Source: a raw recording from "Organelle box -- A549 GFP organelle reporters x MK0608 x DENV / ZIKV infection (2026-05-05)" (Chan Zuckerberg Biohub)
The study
Live A549 human lung adenocarcinoma cells, each well carrying one GFP organelle marker and one mCherry virus reporter, are imaged with or without dengue or Zika virus, and with MK-0608 (a chemical inhibitor of viral genome replication) or its solvent DMSO.

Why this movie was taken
It is one of 16 fields of the uninfected, MK-0608 (30 uM) well, a drug-only condition to set beside uninfected DMSO (F2) and Zika with DMSO (F4). Top left: TOMM20-GFP (mitochondrial outer membrane), a maximum projection that may miss part of the cell depth. Top right: label-free phase, one plane. Bottom left: mCherry pAL17, a ZIKV translocation sensor; from general knowledge, such sensors sit in the endoplasmic reticulum and move into the nucleus once cut by viral protease. Bottom right: merge, GFP green, mCherry magenta. Spinning-disk confocal, 0.353 µm per pixel; 4 frames, at 0, 6, 12 and 18 h after the first. Time of drug addition is not stated. Contrast is fixed, gamma 0.7; bright parts can saturate. Bleaching, drift and focus are uncorrected, and events between frames are unseen. Fields may overlap.

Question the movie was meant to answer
In uninfected cells with MK-0608, do the mitochondria, cell shape and number, and the sensor's distribution change over 18 h, and if so how?

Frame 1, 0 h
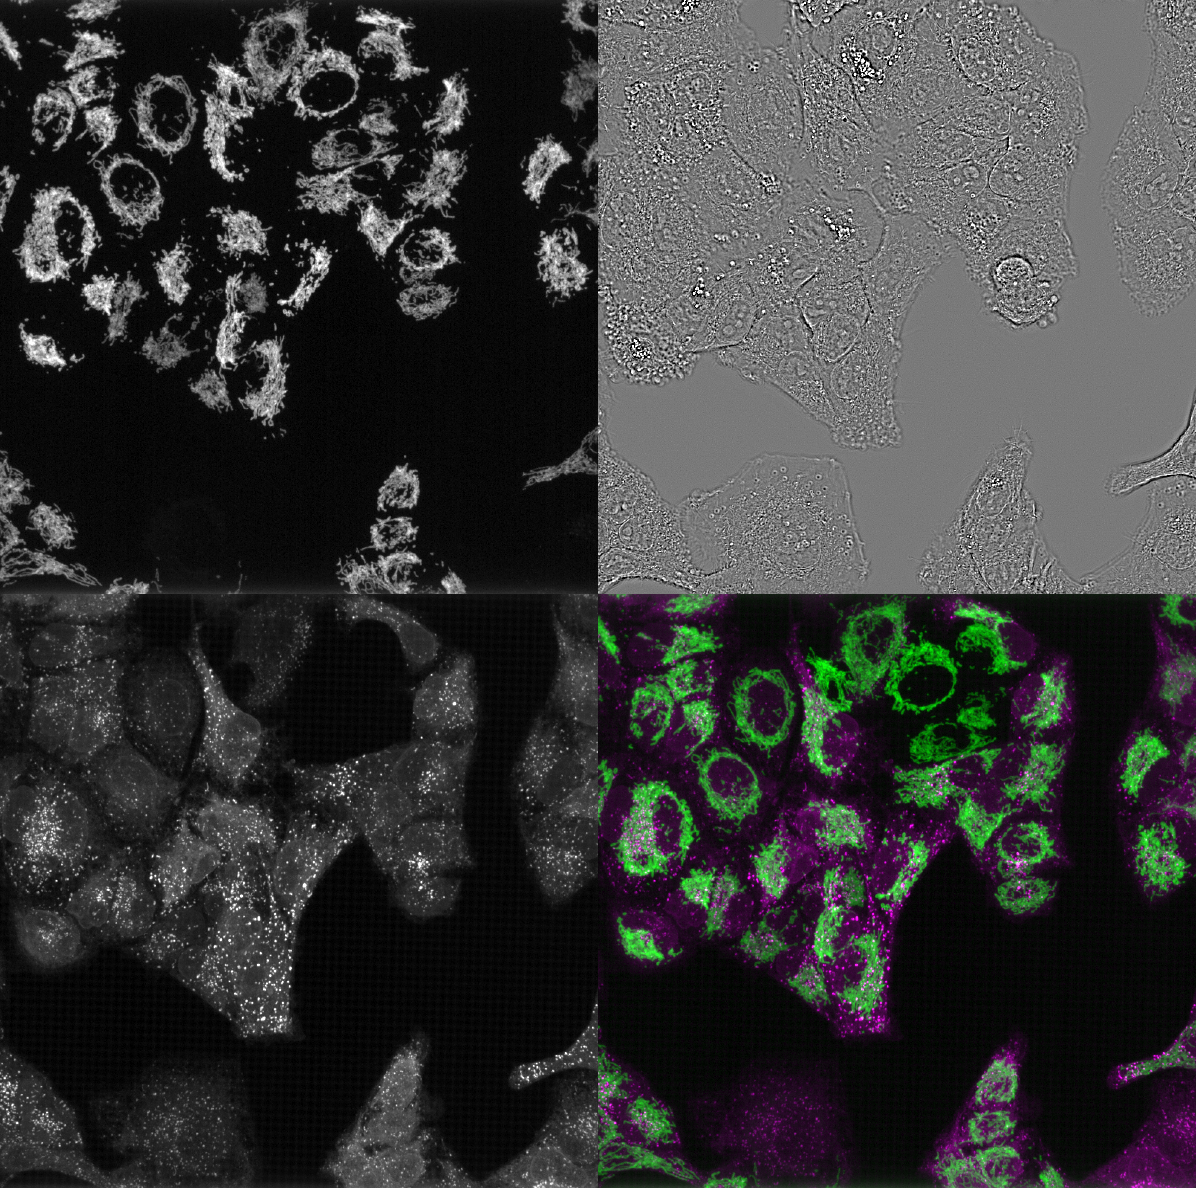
These A549 lung carcinoma cells are growing as an uninfected epithelial island with open space to spread into. MK-0608 is a nucleoside analogue that, in other work, blocks Zika virus replication, acting as its triphosphate on the viral RNA polymerase [PMC4862633]. With no virus here, the well asks what the drug does to the host. Mitochondria are a sensible place to look, since some related 2'-C-methyl ribonucleotides are taken up by mitochondrial RNA polymerase and stop its transcripts [PMC3499576], and stressed mitochondria often fragment or swell.

At this point the mitochondria look healthy: TOMM20 marks mostly threadlike, interconnected networks gathered around or beside the nuclei, with few isolated pieces toward the periphery. Expression varies. Two broad, flat cells, one below the island and one at the lower right, have almost no TOMM20-GFP yet carry the sensor, whereas some cells at the top show the reverse.

The sensor is diffuse with many bright puncta, and no nuclei clearly stand out as filled, as expected without viral protease. The puncta may be lysosomes, where mCherry stays fluorescent [PMC3931630], or sensor aggregates. Phase shows flat, attached cells with broad margins. A rounded, blebbed body at the island's edge has two lobes, each with its own threadlike TOMM20 network, so it is probably a pair of daughters late in division rather than one dying cell. Drug exposure before this frame is unknown, so this is not necessarily an untreated baseline.

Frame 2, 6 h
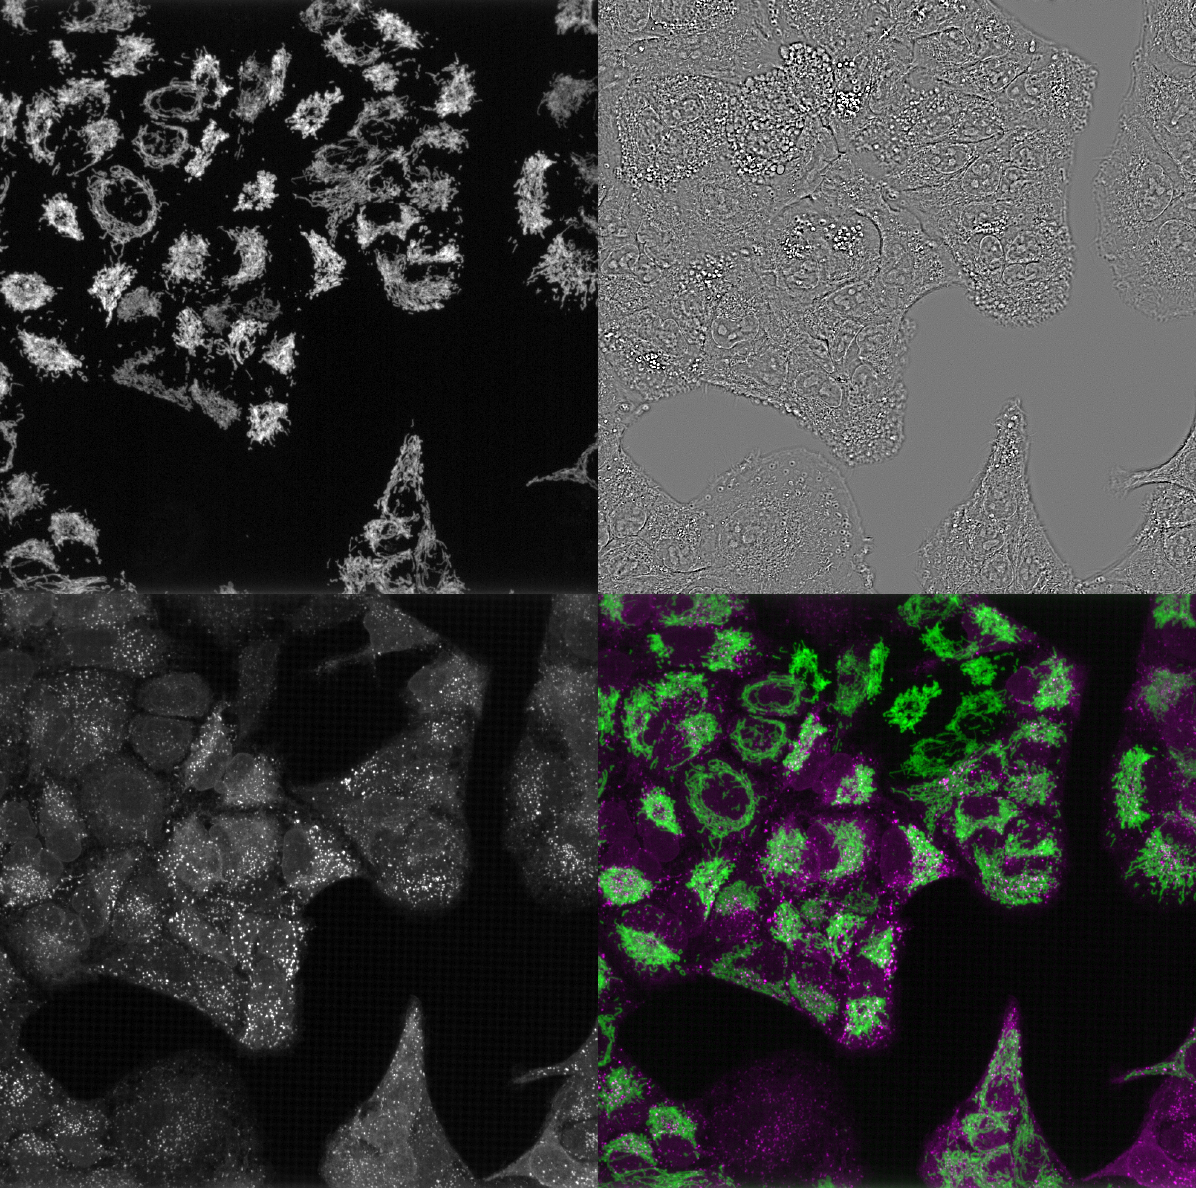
The island keeps spreading and filling in, with cells covering about 77% of the field against 72% at the start, and MK-0608 shows no obvious toxicity by 6 h. The two-lobed rounded body at the island's edge has gone, and flat cells with at least two nuclei and healthy-looking TOMM20 networks occupy that spot. This fits daughters that have re-spread after mitosis, though the division itself was not seen. In the upper left, one large mitochondrial ring is replaced by two smaller neighbouring rings, and the sensor outlines two cells where there had been one: another probable division.

Mitochondria stay mostly threadlike, with no general fragmentation or swelling. In the tapering cell group below the island, they now reach into the tip, which has itself extended. A few compact clusters look lumpier, which may reflect thicker, crowded cells.

Refractile granules now cover the two ring cells and a neighbour. They could be lipid droplets, lamellar bodies, vacuoles or surface blebs left after division; one patch is not evidence of a drug effect.

The sensor remains diffuse and punctate. Some nuclei show as smooth ovals about as bright as their cytoplasm, so there is no convincing nuclear accumulation.

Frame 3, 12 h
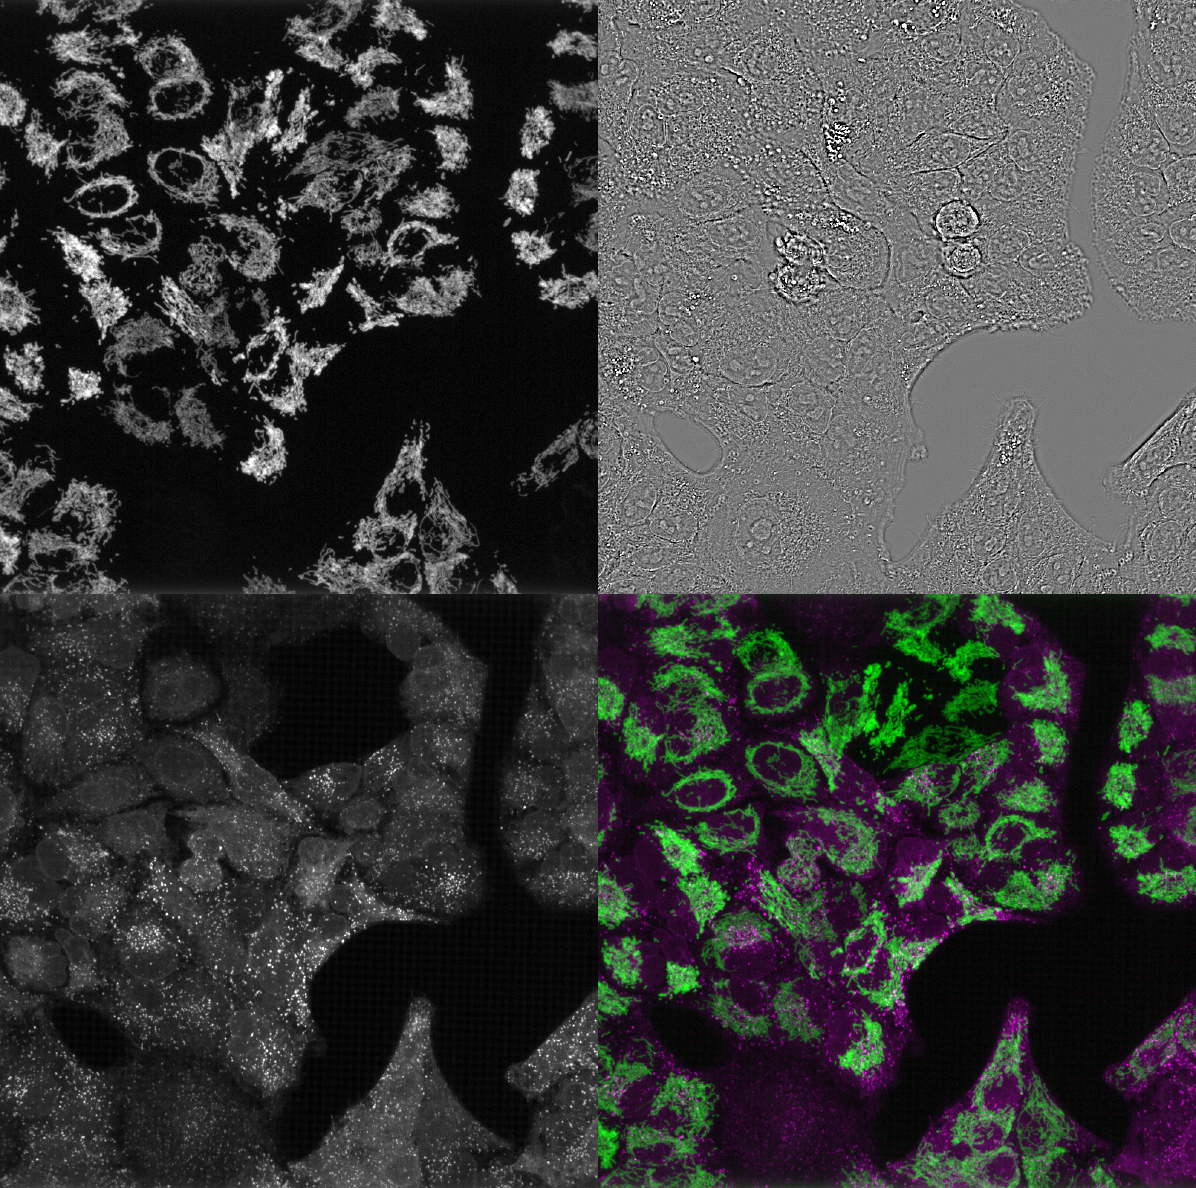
The uninfected cells keep spreading and probably dividing under MK-0608, so the drug has not visibly stopped growth by 12 h. The island has advanced to meet the broad, low-TOMM20 cell below it, leaving a small oval gap, and a thin margin of this merged sheet now reaches the base of the tapering group. Cells cover about 86% of the field.

Several sites look like recent divisions. In the upper left, the remaining large mitochondrial ring has been replaced by two neighbouring ringed cells, as happened to its neighbour by 6 h. Near the right side of the island, two rounded cells sit side by side, each with a small, compact mitochondrial network, probably new daughters that have yet to flatten. A second rounded, more granular pair lies where granules clustered at 6 h. It could also be dividing, but its rough texture leaves early death open.

Mitochondria remain mostly threadlike, and several cells wrap them around the nucleus, arguing against general fragmentation. The large granular patch in the upper left has mostly dispersed, weakening the case for progressive drug-induced vacuolation.

The sensor stays diffuse and punctate, without convincing nuclear filling. The brightest puncta have dimmed by about 15% since 6 h while the diffuse signal has held steady, so uniform bleaching is a poor explanation; turnover of the puncta, cell flattening or focus remain possible.

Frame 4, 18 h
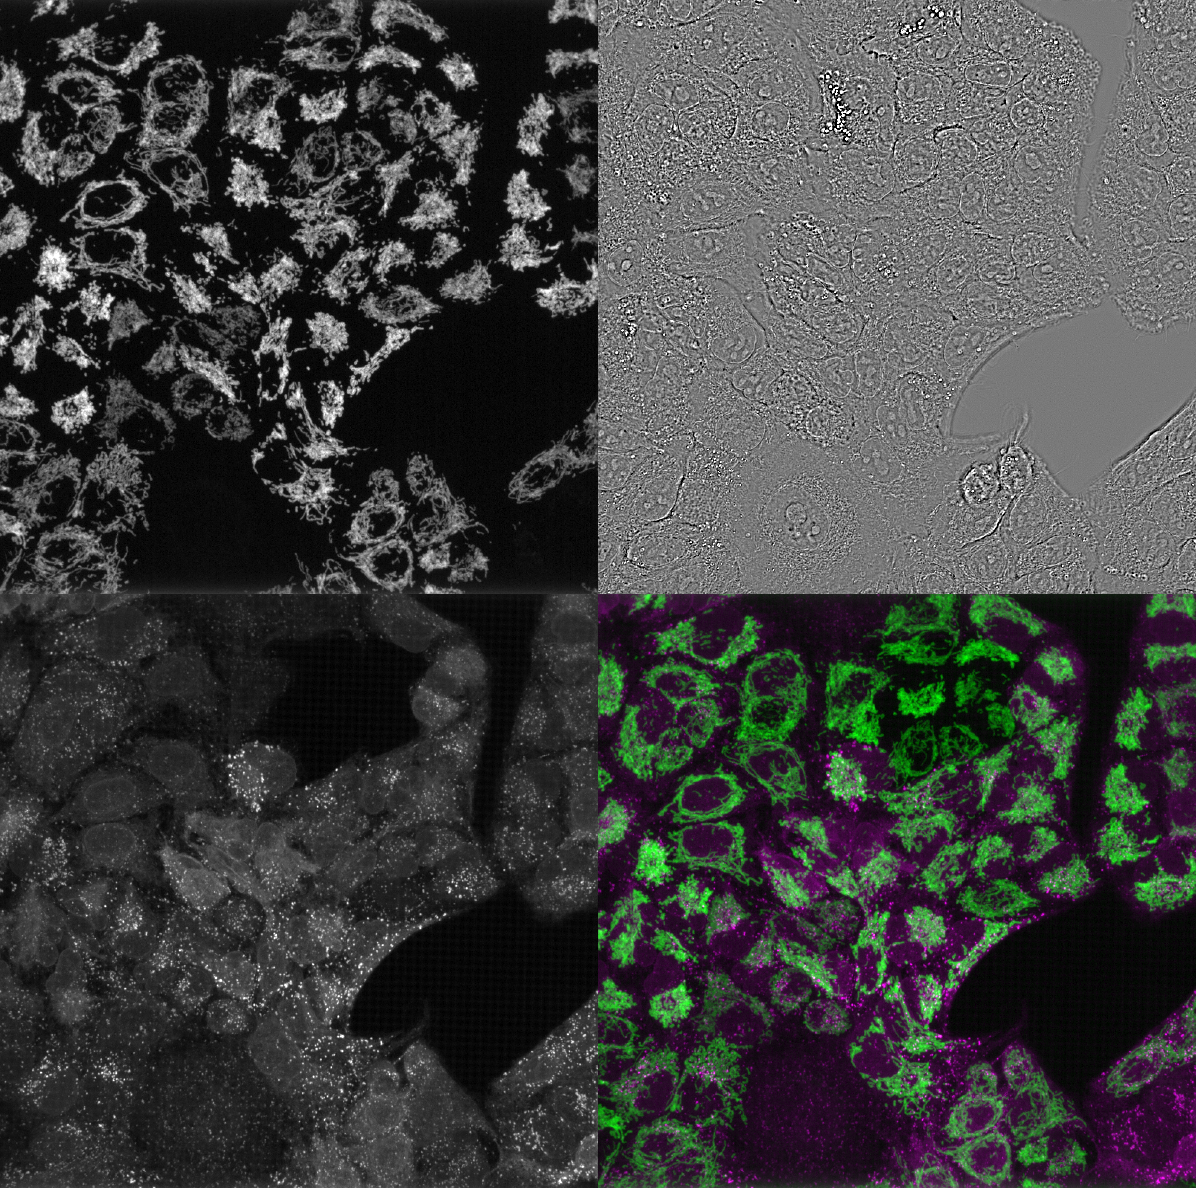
Over the last 6 h the uninfected cells have kept spreading and probably dividing under MK-0608, closing gaps toward a continuous sheet that covers about 91% of the field. The oval gap has sealed, and the island now touches its right-hand neighbour at one point, leaving a narrow cleft above the contact and a larger pocket of open space below it. About 86 nuclei are now visible, against about 51 at 0 h; migration contributes, but there is no sign of cell loss. Flat cells occupy the sites of both rounded pairs. For the granular pair this favours division over death, although some granules persist. A new rounded pair, each with a small TOMM20 network, sits where the tapering group's tip cell had been elongated, with thin strands like retraction fibres left at the old tip: probably fresh daughters.

TOMM20 networks stay threadlike in flat cells and around nuclei. Compact clusters of shorter-looking pieces are commoner in the crowded centre, but thread length per piece has fallen only about 7% since 0 h, and two DMSO fields fall at least as much. Crowding and overlap are therefore likelier than fragmentation by the drug.

The sensor stays diffuse and punctate, with no convincing nuclear filling, consistent with no protease. The brightest puncta are about a quarter dimmer than at 0 h while their density and the diffuse signal are unchanged; DMSO cells show this too. The drug therefore shows no obvious toxicity over 18 h.

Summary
The A549 cells form an epithelial sheet that spreads by extending flat margins and probably by dividing. TOMM20 marks mitochondria that mostly stay threadlike around or beside the nuclei. The sensor, with no viral protease to cut it, stays diffuse and punctate. MK-0608 targets viral RNA synthesis, so this well tests whether it harms the host cells.

At 0 h the cells formed an island with open space around it, and a two-lobed rounded body at its edge. By 6 h flat cells occupied that site, and two smaller mitochondrial rings had replaced a larger one. By 12 h a second large ring had likewise become two, the island had met the broad cell and the tapering group below it, and two rounded pairs had appeared. By 18 h flat cells occupied both sites, the oval gap had closed, the right-hand neighbour had been touched at one point, and a new rounded pair sat at the tapering group's tip. These pairs fit daughters re-spreading after mitosis, but no division was seen directly. Compact mitochondrial clusters became commoner in crowded areas.

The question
Largely answered for visible effects. Cell shape changed through spreading, transient rounding and crowding. Cell cover rose from about 72% to 91% of the field and visible nuclei from about 51 to 86 (counted by eye, to within several cells; migration contributes). Mitochondria show no general fragmentation or swelling: thread length per piece fell about 7%, against about 11–18% in two uninfected DMSO fields and about a third in a Zika field with DMSO. The sensor shows no convincing move into nuclei in any frame, whereas that Zika field has many filled nuclei by 12 h. Its brightest puncta dimmed by about a quarter over 18 h, with their density and the diffuse signal steady. Puncta also dimmed in both DMSO fields, so this is not specific to the drug; turnover, cell flattening or focus could cause it, and uniform bleaching fits poorly. MK-0608 therefore shows no obvious toxicity here. Excluding a subtle effect on growth or respiration needs more wells, cell tracking, functional assays and the time of drug addition.

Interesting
1. A patch of TOMM20-positive cells at the top has sensor no brighter than empty background in every frame. They may be a clone that lost or silenced the reporter. The patch is clear; clonality is a guess. Lineage tracking and reporter DNA and mRNA assays would test it, and these cells would be missed when scoring infection with the sensor.

2. In the upper left, two cells with open mitochondrial rings and few sensor puncta each appear to give two cells, which keep both features (by 6 h for one, by 12 h for the other). This could be an inherited state, or simply flatter cells with better-resolved networks. Confidence is moderate for the pattern and low for the cause. Finer time-lapse, z-stacks and lysosome staining would help.

3. The broad, low-TOMM20 cell below the island stays flat without visible division, and at 12 and 18 h shows a large nucleus with prominent nucleoli; a second broad, sensor-positive cell at the lower right also lacks TOMM20-GFP. The first may be polyploid or senescent, or just long-cycling. Confidence is low, because 18 h is short. DNA content, EdU and senescence markers would distinguish these.

